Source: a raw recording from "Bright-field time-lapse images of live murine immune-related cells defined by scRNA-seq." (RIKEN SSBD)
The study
The depositors filmed single live mouse cells, then isolated each with an automated cell picker and assigned its type by single-cell RNA sequencing. One set covers three cell lines (T cell, leukemia, hematopoietic progenitor), apparently imaged as a mixture (inferred from the file name); another covers primary blood CD4+ T, CD8+ T and B cells.

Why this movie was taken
It is one recording of many in a collection pairing label-free movies with sequencing-defined cell types; it was not chosen for any event. The target cell was typed as leukemia line; any other cell in view is of unknown type. Greyscale bright field, 20x objective, one focal plane; brightness is optical contrast and depends on focus, not a reporter. 30 frames, 1 min apart, 0 to 29 min. The field is 32 x 32 µm, enlarged 4x (0.08 µm per pixel as shown), with fixed contrast and no frame averaging. The crop appears re-centred on the cell in each frame (inferred), so travel cannot be read from position and surroundings may shift. No treatment or control is recorded; medium, temperature and substrate are unknown.

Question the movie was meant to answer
What do the shape, outline and internal texture of this cell look like over 29 minutes, and do they change?

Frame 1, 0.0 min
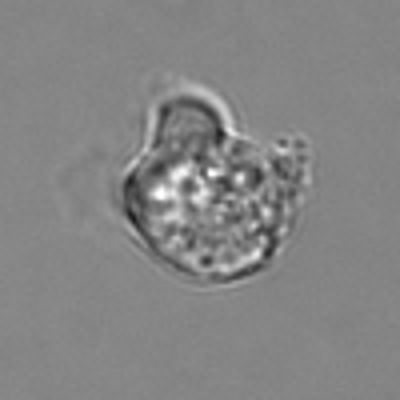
This is a single live mouse leukemia-line cell, a free-living blood-lineage cell. A contractile actin-myosin cortex under its membrane sets its shape and encloses a nucleus and organelle-filled cytoplasm. In other leukocytes, local actin assembly pushes out pseudopods, while cortical tension can drive fluid cytoplasm into blebs where the membrane detaches or the cortex weakens. With no label and no treatment, the recording asks how this outline and internal texture behave over 29 minutes. Contrast comes from refractive differences and focus, so organelles cannot be named with certainty.

The cell starts out asymmetric rather than as a resting sphere. Its body, roughly 14 µm across, has pushed out one blunt lobe about 5 µm wide, whose smooth, nearly granule-free interior contrasts with the crowded body. Larger organelles are therefore apparently excluded from the lobe, which fits either a bleb or an actin-rich pseudopod; whether it rounds up, retracts or spreads should help separate them. The body is packed with granules and vesicle-like bodies, probably including lysosomes, vacuoles or lipid droplets, and no nuclear boundary is clear. On one flank, a ragged granular cluster could be small protrusions, a trailing tail or attached debris. The continuous margin elsewhere suggests a largely intact cell, but one frame cannot establish its viability or any movement.

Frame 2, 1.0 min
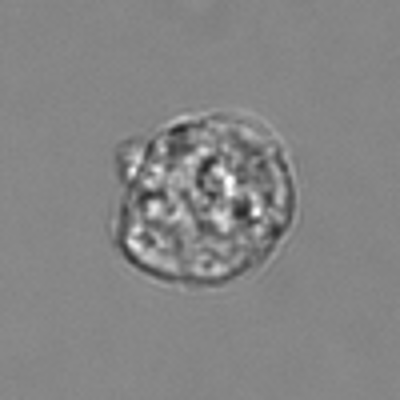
The cell has lost its blunt lobe within a minute and become nearly round, about 14 µm across, so its surface is being remodelled quickly. The likeliest process is retraction. In other cells, a bleb shrinks back over about one to two minutes as a new cortex forms beneath its membrane and myosin is thought to contract it (PMC4632591). Speed alone does not identify the lobe, however, because the thin actin-filled sheets of neutrophil-like HL-60 cells also come and go within about 60 seconds (PMC5614560). The lobe's smooth, rounded outline suits a bleb, but a collapsing pseudopod remains possible. It could also have turned out of the focal plane, because the granules and vesicle-like bodies are so rearranged that none can be matched confidently. Either cytoplasmic flow or rolling of the whole cell would do this.

The ragged cluster has gone from its flank, while a granular knob about 2 µm wide sits on the opposite side. It may be the same material carried round by rotation, or a new protrusion. Next to the former lobe's side, a thin, clear crescent lies beneath the outer edge, possibly a shallow new bleb or the lobe's remnant.

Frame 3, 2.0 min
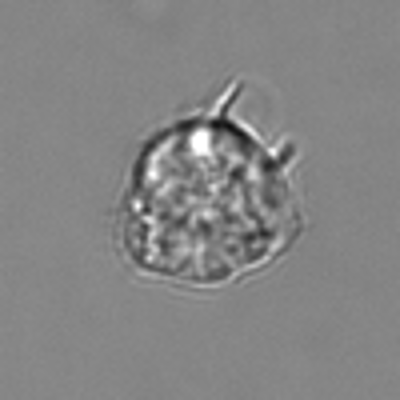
The cell is pushing its surface outward again, now as thin, stiff-looking extensions rather than a blunt lobe. Two straight projections, about 3 and 2 µm long, have appeared on one side within a minute. They are probably supported by bundled or branched actin, either as spikes or as thin membrane folds seen edge-on. A very faint arc between their tips suggests a sheet or clear bleb spanning them, though a diffraction fringe could look similar. Neutrophil-like HL-60 cells build free-standing sheets under 0.75 µm thick that project into the medium (PMC5614560), so such a sheet is plausible in a blood-lineage cell. Just around the margin, a clear, granule-free flange now extends beyond the crowded body, like a thin lamella or shallow bleb.

These shapes suggest that the cell makes actin-driven protrusions, whatever the first lobe was. The granular knob is no longer distinct, and the interior looks finer, with one strongly refractile spot beneath the spiked margin. No granule can be followed across this interval, so rolling or a focal shift could account for much of the internal change and bring existing protrusions into view.

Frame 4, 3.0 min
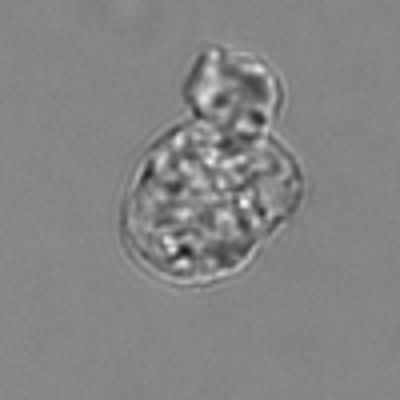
The cell has thrown out a large protrusion from the spiked side, about 8 µm wide and 6 µm long, joined to the body by a narrower neck of about 5 to 6 µm. It occupies roughly the site of the two spikes and the faint arc between them. This favours my earlier idea that they were edges or folds of a thin membrane sheet rather than separate rods.

One side of the new lobe is angular and the other rounded, with coarse light and dark patches inside. A simple pressure-filled bleb is usually smoother, so a folded, actin-driven ruffle is more likely, though cytoplasm may also have flowed into a bleb. The narrow neck might reflect cortical contraction at its base, but no actin or myosin is labelled.

The clear flange has become a rounded, granule-poor bulge on the adjoining flank. The strongly refractile spot is gone and the granules are rearranged again, so rolling or refocusing could still have turned a protrusion into view.

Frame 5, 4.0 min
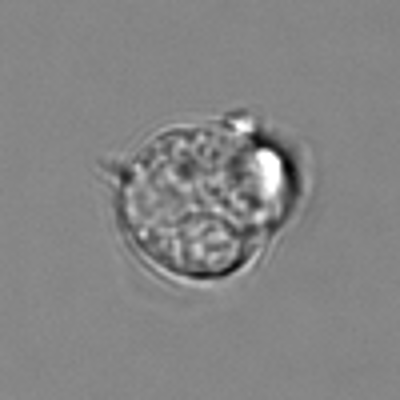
The cell has lost its second large protrusion within a minute and is nearly round again, about 14 µm across. Cortical contraction may have drawn the lobe back; even full return of its cytoplasm would widen the body only slightly, so the unchanged diameter cannot exclude that. Alternatively, the lobe has tipped out of the focal plane. A strongly refractile patch, about 2 by 4 µm and edged by a thick shadow, now lies on the adjoining flank where the granule-poor bulge was. A folded ruffle or steep lobe seen end-on could act as a lens and produce this, favouring at least some tipping or rolling.

The surface is not quiet: a small knob remains beside the patch, and a tapering spike about 2 µm long, probably actin-supported, projects from the opposite side. An arc now encloses a granular region about 5 µm wide inside the body. It could be a large vacuole, part of the nuclear edge or a lobe overlapping the cell.

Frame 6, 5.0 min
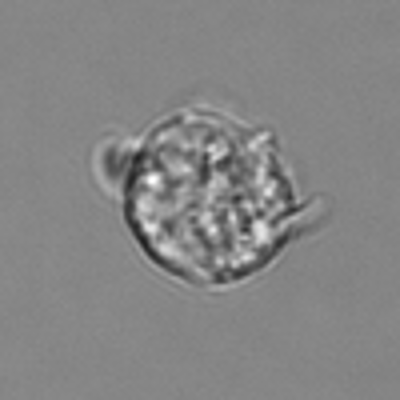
The cell keeps a rounded body, still about 14 µm across, while remodelling its surface at several sites at once. Where the tapering spike stood, a smooth, rounded lobe now projects about 3 µm. The cortex may have yielded there and let a small bleb swell, or a thin fold may have turned to show its broad face, so the earlier spike need not have been a filopodium.

On the opposite flank, the refractile patch has vanished and a narrow, straight projection reaches about 3 µm outward from nearby. Its edge continues inward across the cell margin, which fits a membrane ridge or actin-supported sheet seen edge-on better than a simple hair-like spike. The patch was therefore probably a short-lived fold or lens effect rather than a lasting body. The enclosed granular region has also disappeared, weakening the nuclear-edge and large-vacuole readings, though rolling or refocusing could hide either. Granules remain crowded but cannot be matched.

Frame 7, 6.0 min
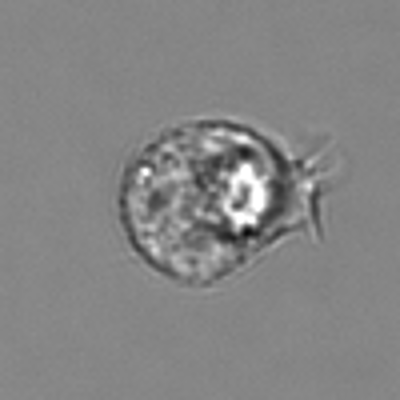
The cell has gathered its visible protrusions on one flank. The smooth lobe on the opposite side is gone within a minute, as either a retracting bleb or a short-lived actin sheet can be, and a fold turning edge-on would look the same. Where the narrow projection stood, the body now draws out into a clear, granule-poor extension about 2.5 µm long, ending in a crosswise edge about 4 µm long and several fine spikes. Probably branched actin is spreading a thin sheet whose rim is folded and bundles stiffen the spikes. The spikes could equally belong to a sheet that is failing, since about three-quarters of HL-60 sheets end by collapsing into filopodium-like threads (PMC5614560). This supports the sheet reading, but a trailing, uropod-like tail is possible because travel cannot be judged.

Just behind it, an intensely refractile patch about 3 by 5 µm has a grey centre and deep shadows. It resembles the 4-minute patch and could be a steep lobe or ruffle seen end-on, or a large vacuole. A refractile granule near the opposite margin may be the same one as before; if so, rolling was limited and more of the change is true remodelling.

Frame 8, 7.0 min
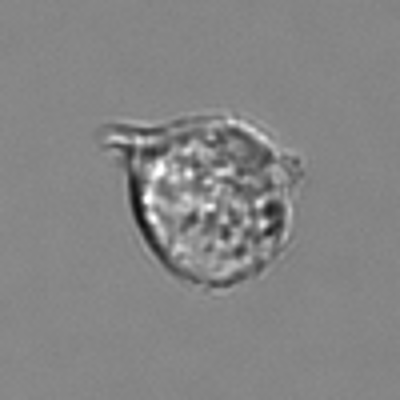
The cell has switched its most prominent protrusion to the opposite flank and drawn its body into a teardrop. A straight, blunt extension about 3 µm long and under 2 µm wide now projects there, and its upper edge runs smoothly into the cell margin. That continuity fits an actin-supported membrane sheet or ridge seen edge-on better than a round, pressure-driven bleb. The former clear extension and its crosswise rim are gone, leaving a granular knob about 2 µm wide that may be a collapsed, crumpled remnant. Retraction on one side with new outgrowth on the other would do this, but a roll could also carry the same sheet across.

The intensely refractile patch has vanished for the second time within a minute, which weakens the large-vacuole reading and favours a transient fold or steep lobe acting as a lens. The lone refractile granule cannot be matched with confidence among the row of bright spots now along that margin, so the suggestion of limited rolling is not confirmed.

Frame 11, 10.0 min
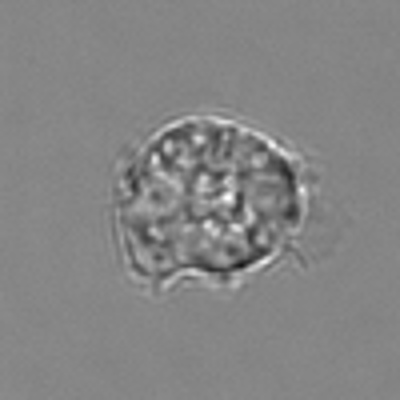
The cell keeps relocating its protrusions while its body changes shape, so remodelling has not settled. The straight extension was lost within a minute as the body rounded up, leaving refractile spots near its base that could be a collapsed fold. A knob about 2 µm wide stood on another flank, followed a minute later by a cluster about 5 µm across capping the narrow end of an egg-shaped body. The cluster may be small blebs or crumpled ruffles, perhaps gathered at a contracting tail. It has now disappeared, and the body is broader, about 15 by 13 µm.

A shallow notch now sets off a lobe, possibly where local cortical tension indents the surface. On the neighbouring flank, a spike about 2.5 µm long accompanies a very faint outer arc, repeating the 2-minute pattern and again suggesting a thin actin-supported sheet. Rounded bodies stand out more clearly inside, but cannot be matched with earlier granules; rolling or refocusing remains possible. The knobs' brief appearances make fixed debris less likely.

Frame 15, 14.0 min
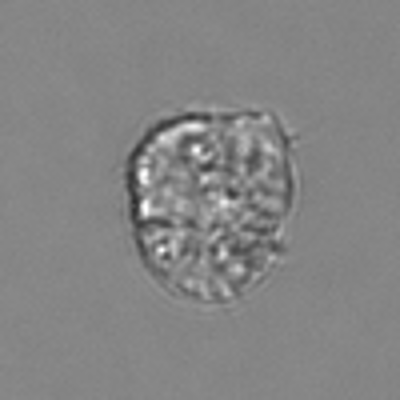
The cell has run through another cycle of extension and withdrawal, ending with a smoother outline but no lasting front. One minute after the spike and faint arc, a crumpled lobe about 4 µm long stood on that flank. This repeats the 2-to-3-minute sequence and supports a thin sheet, probably actin-driven, that folds or turns. The body then became angular, with blurred extensions at two corners, so some protrusions probably reach above or below the focal plane. By 13 minutes, a ruffled lobe hung from a narrow base on one flank while a clear, curved flap rose opposite. Both have since disappeared.

The body is now about 13 by 15 µm, with one flattened side and only tiny projections. A dark crease about 5 µm long runs inward from near the lost lobe's base. The lobe may have folded onto the cell, or the cortex may have contracted locally; a single-sided crease gives little support for division. Rolling could still contribute, since the granules cannot be matched.

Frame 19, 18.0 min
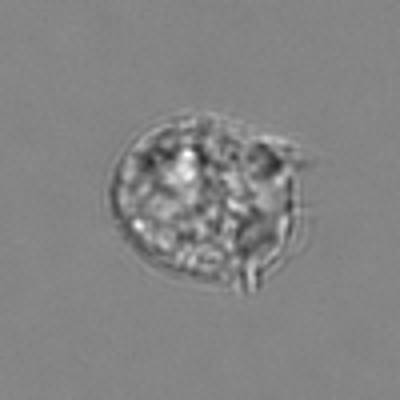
The cell keeps extending and reshaping thin membrane sheets without settling on a front. The 14-minute crease was gone within a minute, so it was a transient fold or dent rather than a division furrow. At 15 minutes a clear, curved flap 6 to 7 µm long hugged one flank, beside a smaller dark-edged bulge. A minute later a clear crescent lined the flap's margin, while a smooth, arc-edged lobe 5 to 6 µm across appeared to overlap the neighbouring side, suggesting that protrusions also rise out of the focal plane.

By 17 minutes a straight, blunt projection about 4 µm long stood near the former flap. On the opposite flank, an intensely refractile patch about 2 µm wide lay under a thickened dark margin. It no longer lines that margin a minute later, so like the 4- and 6-minute patches it was probably a passing fold or steep lobe. Now a double-edged stub about 2.5 µm long remains near the former projection, its edge running back along the margin beside a granule-poor zone. This continuity favours a probably actin-supported sheet seen edge-on, then partly retracted or tilted. A dark, rounded patch about 3 µm across beside small spikes could be a vacuole or another fold. The body remains about 15 by 13 µm, and the footprint stays near 170 to 180 µm², showing no progressive swelling or shrinkage, but rolling is still possible.

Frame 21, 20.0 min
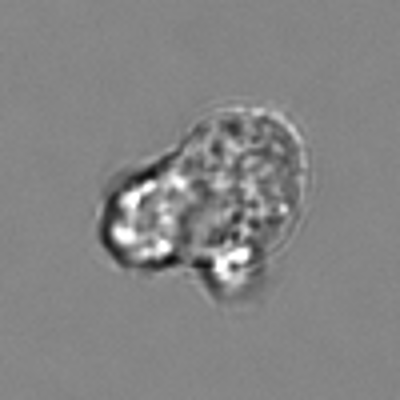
The cell now commits far more of its volume to protrusion, changing from a rounded body to an elongated, lobed form about 18 µm long. At 19 minutes a clear lobe about 4 to 5 µm wide bulged from one flank, enclosing a single ring-like, vesicle-sized body, while a creased flap curled along another side. By 20 minutes the clear lobe's flank has become a blunt extension about 8 µm wide, crowded with refractile material. Cytoplasm and organelles have probably flowed into a bleb or pseudopod, perhaps driven by cortical contraction elsewhere, though rolling could contribute.

A second lobe, about 4 µm wide, lies near the former flap. Both lobes have bright interiors and heavy shadows, unlike the finer main body, so they probably sit at another focal height. This supports reading the earlier refractile patches as steep lobes. The broad, unequal waist gives little support for division, and one frame cannot show whether this polarity will last.

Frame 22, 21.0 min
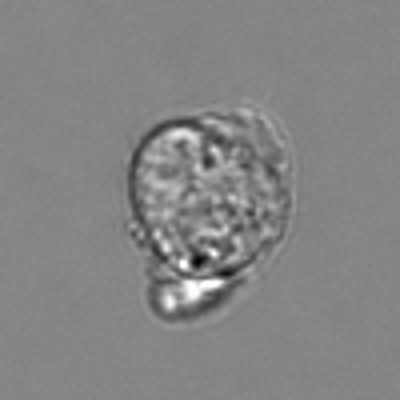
The cell has abandoned its elongated form within a minute: the broad, organelle-crowded extension is gone and the body is rounded again, about 13 µm across. The polarity was therefore brief. Its cytoplasm has probably been drawn back by cortical contraction, although the lobe could have rolled over the body.

The cell now carries a cap about 7 to 8 µm wide and 3.5 µm deep, near the former smaller lobe. The cap is smooth-edged and intensely refractile inside, as that lobe was, with few distinct granules. The lobe has therefore probably broadened, though a new protrusion may have replaced it. Its brightness suggests a steep or thick lobe rather than a flat sheet lying in focus. A continuous dark arc separates it from the crowded body. In other cells, a fresh bleb can leave the old cortex at its base, which would hold organelles back this way. A folded, actin-driven flap passing under or over the body would show the same boundary, and the cap's tapered, uneven shape fits that at least as well.

A small knob, about 1 µm, sits on the adjoining flank, and a pale crescent lines the opposite margin, so remodelling continues at several sites.

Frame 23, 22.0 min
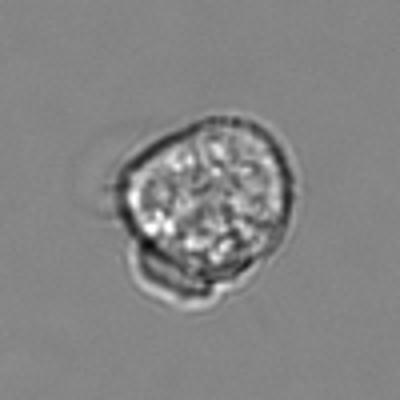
The cell keeps its cap for once, but makes it shallower, while a thin sheet probably spreads from a neighbouring flank. A protrusion in the same place still spans about 6 to 7 µm, so its width has hardly changed, but it has flattened from about 3.5 to 2 or 2.5 µm deep and lost its intensely refractile interior. A steep lobe would do this as cortical contraction draws it in, or as it tilts into the focal plane. Its nearly parallel edges and abrupt, squared end favour a folded, actin-supported flap over a rounded bleb, though a retracting bleb can also crumple. If it is the same cap, the cell rolled little over this minute.

The body has straightened along one side into a blunt corner. From there a very faint arc reaches about 3 to 4 µm outward, with two short spikes inside it. This repeats the 2- and 10-minute pattern, each followed by a lobe within a minute, so another may form here.

The small knob and pale crescent are gone. The darker margin and brighter granules probably reflect a focal shift, not a change in cell contents.

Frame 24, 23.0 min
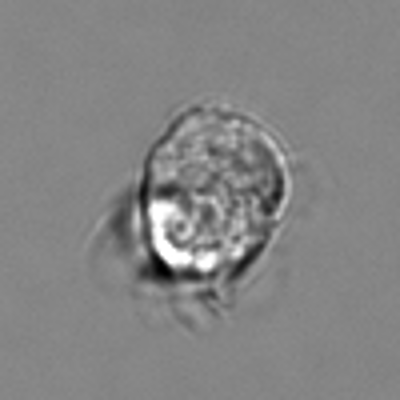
The cell is probably spreading a thin, folded sheet around one end while its in-focus body narrows to about 12 by 14 µm. The faint arc beside the blunt corner has become a broader, granule-free veil reaching about 4 µm outward. It has not filled into the compact lobe I suggested might form. Where the flattened cap sat, blurred, creased streaks now extend about 4 µm, so the cap has probably unfolded or tilted out of focus rather than been fully withdrawn. Branched actin would explain such thin, pleated membrane, though none is labelled.

Just inside this end, an intensely refractile crescent about 6 µm long curves around a ring-like body about 2 µm across, probably a vesicle or vacuole. The crescent's position beside the blurred folds supports the steep-lobe, lens-like reading of earlier patches. The narrower outline may mean cytoplasm has shifted above or below the focal plane, or that the cell has rolled; it does not establish volume loss.

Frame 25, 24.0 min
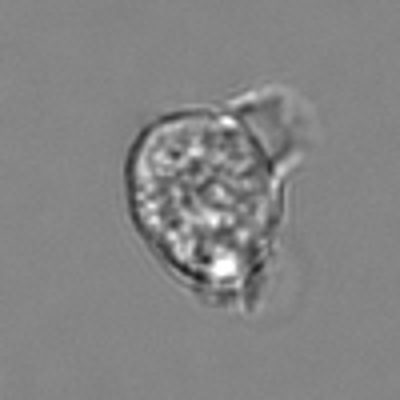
The cell now holds a broad, clear membrane flap on the flank opposite the former veil, either pushed out within the minute or rolled into view. The flap is about 6 µm wide at its base and 5 µm deep, with two straight, refractile sides joined by a very faint outer rim. This is an enlarged version of the spikes-and-arc pattern at 2 and 10 minutes, and strengthens the view that those spikes were the edges of one thin sheet. Branched actin probably supports it; a cup-like ruffle cut across would look similar, but no engulfment is visible. The body's dark margin continues beneath the flap, and granules stay out of it.

The veil has gone, and the creased folds have shrunk to a stub beside a new faint arc. The refractile crescent is now a patch about 2 µm across, consistent with a transient fold or lens effect. Neither the ring-like body nor other granules can be matched, so rolling remains possible.

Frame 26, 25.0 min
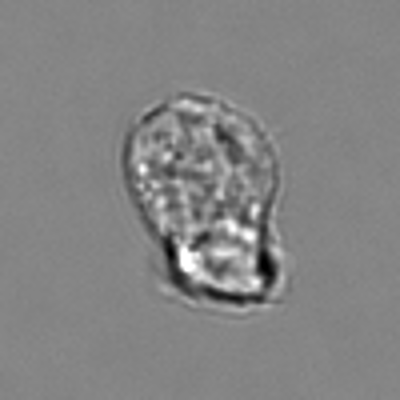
The cell has drawn out again into a pear shape about 17 µm long, with a broad, blunt lobe about 8 to 9 µm wide extending from the end that carried the refractile patch and creased stub. Cortical contraction has probably pushed cytoplasm into this end, because organelle-like material fills it, unlike the clear flaps. This resembles the 20-minute form, again reached within a minute. The lobe's heavy shadow and bright inner rim suggest that it sits higher or lower than the finer-looking body, supporting the steep-lobe reading of the patch there.

On the opposite flank, the clear flap no longer projects. A dark streak 3 to 4 µm long now lies inside the new margin, roughly parallel to the former body edge, with a granule-poor zone outside it. The flap has probably folded onto the cell or merged with an expanding margin. A row of bright granules on the other side may be the same as before, which would limit rolling, but the match is uncertain.

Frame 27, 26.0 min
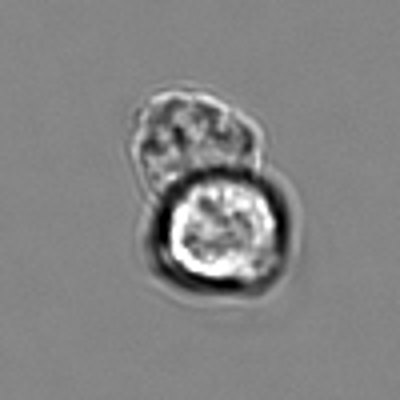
The cell keeps its polarised form for a second minute, unlike at 20 minutes, and has probably moved much of its volume into the leading or trailing lobe, though direction of travel is unknown. That lobe has swollen from about 8 to 9 µm to a nearly round mass about 11 µm across, while the former body has shrunk to a cap about 10 µm wide with some 7 µm exposed. Overall length is still about 17 µm and the footprint barely changes, from about 184 to 189 µm², which fits redistribution of one cell's contents. Cortical contraction of the old body could drive cytoplasm into the lobe.

The two parts now have opposite edge contrast, so they probably lie at different heights, with the round mass overlapping the cap; tilting or refocusing could therefore exaggerate the transfer. This supports the steep-lobe reading of earlier refractile patches. Another, apparently single, cell of this line takes a similar form, with a finer end and a bright, dark-edged mass. The boundary resembles a cleavage furrow, but an overlapping edge explains it as well, and no separation or chromosomes are visible. A second cell of similar size would have added much more area, and none was in view a minute earlier, so its arrival is unlikely.

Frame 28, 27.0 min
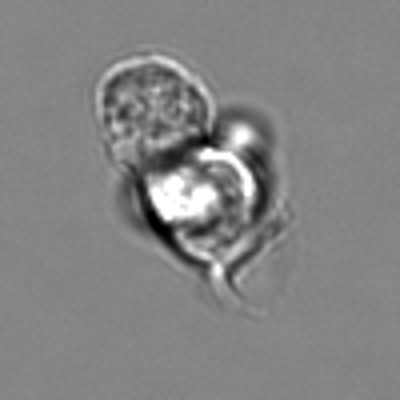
The cell holds its two-part form for a third minute and now puts all its visible protrusions on one part, as a cell with separate front and rear would. The finer part is smooth and 9 to 10 µm wide, with about 8 µm exposed; the refractile part is still 10 to 11 µm across. Volume transfer has therefore not continued, and overlap probably exaggerated the shrunken cap at 26 minutes. In other leukocytes, actin-rich sheets mark the front and a uropod the rear (PMC2808253). The smooth part may be such a rear, but travel cannot be read here.

From the refractile part's far end, two edges about 5.5 and 7 µm long diverge beneath a very faint outer arc. This is the largest repeat of the spikes-and-arc pattern, again fitting a thin, probably actin-supported sheet. A blurred lobe beside the junction probably lies out of focus.

The junction has narrowed from about 9 to 7 µm, perhaps through cortical contraction around a neck, or less overlap. The more equal parts recall division, but another cell of this line keeps a smooth, necked end for most of its recording without dividing, so persistence over three minutes is weak evidence. Dividing cells usually round up first, and this cell was elongating and spreading sheets instead. Two touching cells remain possible but less likely.

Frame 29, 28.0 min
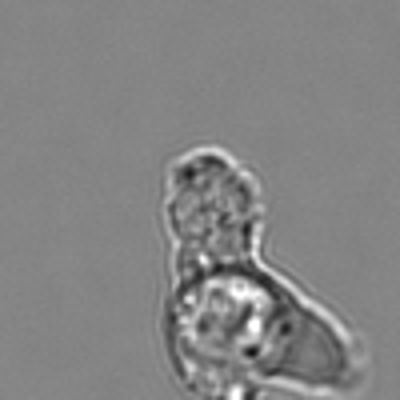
The cell stays two-part for a fourth minute but stretches further: its finer part has narrowed from about 10 to 7 µm and now shows 9 to 10 µm of its length. The visible cell exceeds 20 µm and its far end is cut off by the crop, so total size and volume are unknown.

A clear flap about 6 µm long, nearly free of granules, now broadens from the refractile part's flank, probably an actin-supported sheet. Its margin continues up the finer part without a cleft, and the opposite side is also nearly continuous. The dark arc between the parts therefore looks more like a thick body's edge overlapping thinner cytoplasm than a furrow. This favours one elongated cell, weakening division and the two-cell reading without excluding either.

The refractile part shows more internal detail, so it has probably tilted or settled closer to focus. Cortical contraction may be squeezing cytoplasm between the parts.

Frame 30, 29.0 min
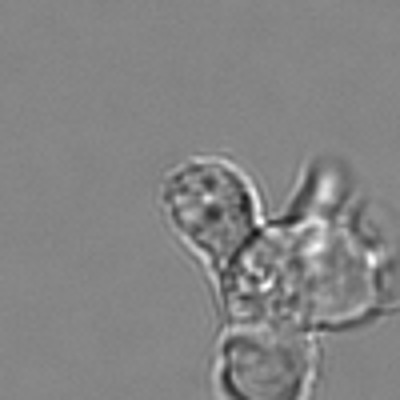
The cell now branches into at least three parts, with protrusions concentrated on the granular part. That part has broadened to about 12 by 9 µm, and a blurred projection about 4 µm wide rises from it, probably above or below focus. The clear flap has gone, perhaps folded or merged into this spreading margin. A smooth-edged body 7 to 8 µm wide now lies against the side away from the finer part. It could be another lobe or a neighbouring cell; the crop cuts it off.

The finer part remains smooth and about 7 µm wide, like a uropod-like rear beside an active front, though travel is unknown. Its junction has pinched from about 7 to 4 µm, with a dark line spanning the neck. The cleft is one-sided: along the opposite side, the margin runs on into the granular part unbroken. Cortical contraction or an overlapping fold would narrow one cell this way more readily than an encircling furrow, and a contact between two cells would usually notch both sides.

The visible footprint is at least a third larger than that of the rounded cell, but this need not mean added cells. Another cell of this line, apparently single, covers about 190 to 290 µm² while spread and takes a similar three-armed form, so flattening and thin sheets could account for the increase. One branched, polarised cell remains the best reading. Division and a neighbour are not excluded, and the recording ends without a settled shape.

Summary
This mouse leukemia-line cell remodels its surface continually. Probably, actin assembly spreads thin membrane sheets, while actin-myosin contraction retracts them or drives cytoplasm into lobes; neither protein was labelled. From 0 to 18 min, a granule-packed body, mostly 13 to 15 µm across, bore a blunt lobe (0 min), a larger lobe (3 min), and sheets, knobs and spikes on changing flanks. Most protrusions vanished or changed form within one or two minutes, and none became a lasting front. At 20 min the cell elongated to about 18 µm, and at 21 min it was round again. A cap (21 to 22 min) and a broad clear flap (24 min) followed. From 25 min a refractile, organelle-filled lobe enlarged, and a two-part form persisted from 26 to 28 min before branching at 29 min. The footprint stayed between about 167 and 204 µm² until 26 min, so shape changed without obvious growth, then rose to at least 247 µm². One cell polarising and flattening is the best reading of the end; a neighbour or division is less likely but not excluded. Rolling and focal shifts may contribute throughout.

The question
The movie answers partly. The outline clearly changes: a lobed body (0 min) becomes rounded with small protrusions (5 and 18 min), bears a clear, granule-free flap (24 min) and ends branched (29 min). Between protrusions it repeatedly returns to a rounded form until about 24 min. The interior stays crowded with granules and vesicle-like bodies, but their arrangement and contrast change almost every minute. Successive interiors match no better than ones eight minutes apart, so no granule could be followed, and cytoplasmic flow cannot be separated from rolling or refocusing. The last frames are least certain, because the crop cuts off the structure. Their added area need not include another cell, since a spread cell of this line covers about 190 to 290 µm². Volume, travel and organelle identity are not answered.

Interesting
1. Spikes joined by a faint arc recur (2, 10, 24 and 27 min), and granules stay out of the 24-minute flap. Apparent spikes may be the edges of thin, actin-supported sheets. Neutrophil-like HL-60 cells make free-standing actin sheets under 0.75 µm thick that last about a minute (PMC5614560), which fits the turnover here. Confidence is moderate to high for sheets, lower for actin. Three-dimensional imaging with membrane and F-actin reporters, plus Arp2/3 inhibition, would test this.

2. Protrusions switch flanks without a lasting front until about 25 min. Polarity may be unstable, perhaps because adhesion is weak. Other cells of the line differ: one stays round with only brief protrusions, and another keeps a smooth, necked end for most of its recording. This cell may therefore pass from the first state towards the second. Confidence is moderate for switching, since rolling could mimic it, and low for the cause. Compare adhesive and non-adhesive substrates, imaging every few seconds with Rac and myosin reporters and a marker of cell rotation.

3. The multi-part form from 26 min probably reflects one cell gaining a front and a uropod-like rear, with contraction moving cytoplasm between them. Protrusions lie on one part only, the cleft at 29 min is one-sided, and another cell of the line takes similar forms. Confidence is moderate for one cell, and low for the mechanism and for which end leads. The uncropped, longer recording could reveal travel or a neighbour; DNA and membrane labels would distinguish one cell, two cells and cytokinesis, and myosin inhibition would test contraction.

